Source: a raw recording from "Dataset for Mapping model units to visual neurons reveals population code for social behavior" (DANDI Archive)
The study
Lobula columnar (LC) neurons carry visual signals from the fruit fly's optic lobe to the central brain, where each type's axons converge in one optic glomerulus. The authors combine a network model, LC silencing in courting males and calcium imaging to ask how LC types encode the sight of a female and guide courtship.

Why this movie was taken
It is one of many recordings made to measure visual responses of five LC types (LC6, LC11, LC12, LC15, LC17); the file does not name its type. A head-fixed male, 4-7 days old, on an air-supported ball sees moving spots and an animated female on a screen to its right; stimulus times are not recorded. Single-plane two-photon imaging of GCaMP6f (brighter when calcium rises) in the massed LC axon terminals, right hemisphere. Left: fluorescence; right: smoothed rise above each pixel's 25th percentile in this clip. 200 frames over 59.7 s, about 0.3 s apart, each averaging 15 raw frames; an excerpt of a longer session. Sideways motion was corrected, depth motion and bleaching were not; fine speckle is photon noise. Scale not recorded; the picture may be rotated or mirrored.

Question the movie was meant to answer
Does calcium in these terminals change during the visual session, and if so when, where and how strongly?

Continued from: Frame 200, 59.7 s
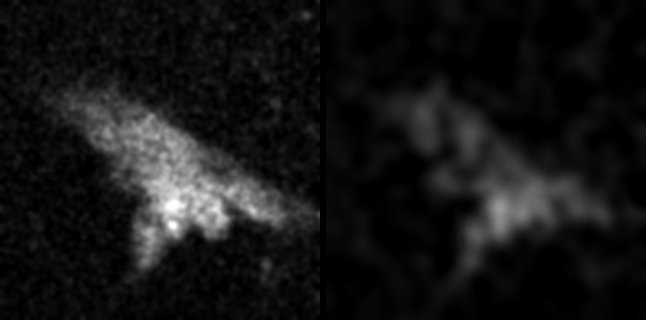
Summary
LC neurons collect visual features through lobula dendrites and send their output to one glomerulus, where depolarization opens calcium channels in the terminals and drives transmitter release. GCaMP6f reports that calcium for the packed population. Here the terminals stayed near rest for most of the minute, as from 48.6 to 54.6 s. Bouts interrupted this: strong ones at 4.5 to 6.6 s, 31.8 to 33.0 s, 43.2 to 43.5 s and 58.8 s to the end of the clip, and weaker ones at 28.5 to 29.1 s, 46.8 to 48.0 s and 57.3 to 58.2 s. Compact spots, probably boutons, lit up in the lobes and mostly faded within about a second, compatible with calcium clearance and indicator decay; the first bout lasted about two seconds.

Seven times the brain probably moved in depth, beginning near 1.5, 9.6, 18.6, 28.5, 36.9, 45.6 and 55 s, the fifth and seventh times twice in quick succession. The longest lobe thinned, the arm's end and branch strengthened, and the spot below the branch vanished; each displacement later reversed.

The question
The movie answers this partly. Terminal calcium probably does change. The best evidence is at 5.7, 32.1, 43.5 and 59.1 s, when boutons brightened within an unchanged slice, whereas displacement lowers the lobes. The bouts are strongest in the lobes and weaker in the arm and body. The peaks near 5.7 and 32.1 s are about equal; the lobe rise at 59.1 s is about three quarters, and at 43.5 s about 60%, of the one at 32.1 s. These are rough, because the brightest spots saturated and the background fell during the first bout.

That fall, from 4.5 to 6.3 s, is the one hint of a stimulus. It begins with the calcium rise, and the response collapses just after the background returns. Similar drops coincide with responses in two other flies of the dataset, so they probably report stray light from the screen and the first bout was probably visually driven. A change in detector offset is not excluded. No such change accompanies the other bouts, so their cause is unknown. Small responses during displacement may be hidden.

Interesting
1. The displacements recur about every 8 to 10 s and reach similar slices. This could reflect rhythmic muscle or gut contractions, or movements evoked by a repeating stimulus. Three calcium bouts accompany or closely follow a displacement (28.8, 46.8 and 57.3 s), but four displacements had none, so any movement-related input is a guess. I am fairly sure of the recurrence, not of its cause. Synchronized video of proboscis, abdomen and legs, with volumetric imaging and a calcium-insensitive second fluorophore, would test it.

2. Different bouts light different boutons. The patterns at 32.1, 43.5 and 59.1 s are nearly the same, those at 5.7 and 57.5 s are largely distinct. Different stimuli may recruit different axons of one LC type, although no obvious retinotopic map has been found in the LC6 glomerulus (PMC7744102). I am fairly sure of the patterns, not of what selects them. Known stimulus positions and sparse labelling would show it.

3. Boutons at the base of the longest lobe outlast others at 43.8 and 59.7 s, but not at 32.7 to 33.0 s, when boutons along that lobe and in its farther neighbors persist as long. Slow clearance in fixed terminals would not change between bouts, so different firing durations are likelier. I am moderately sure. Faster imaging of single axons could test it.

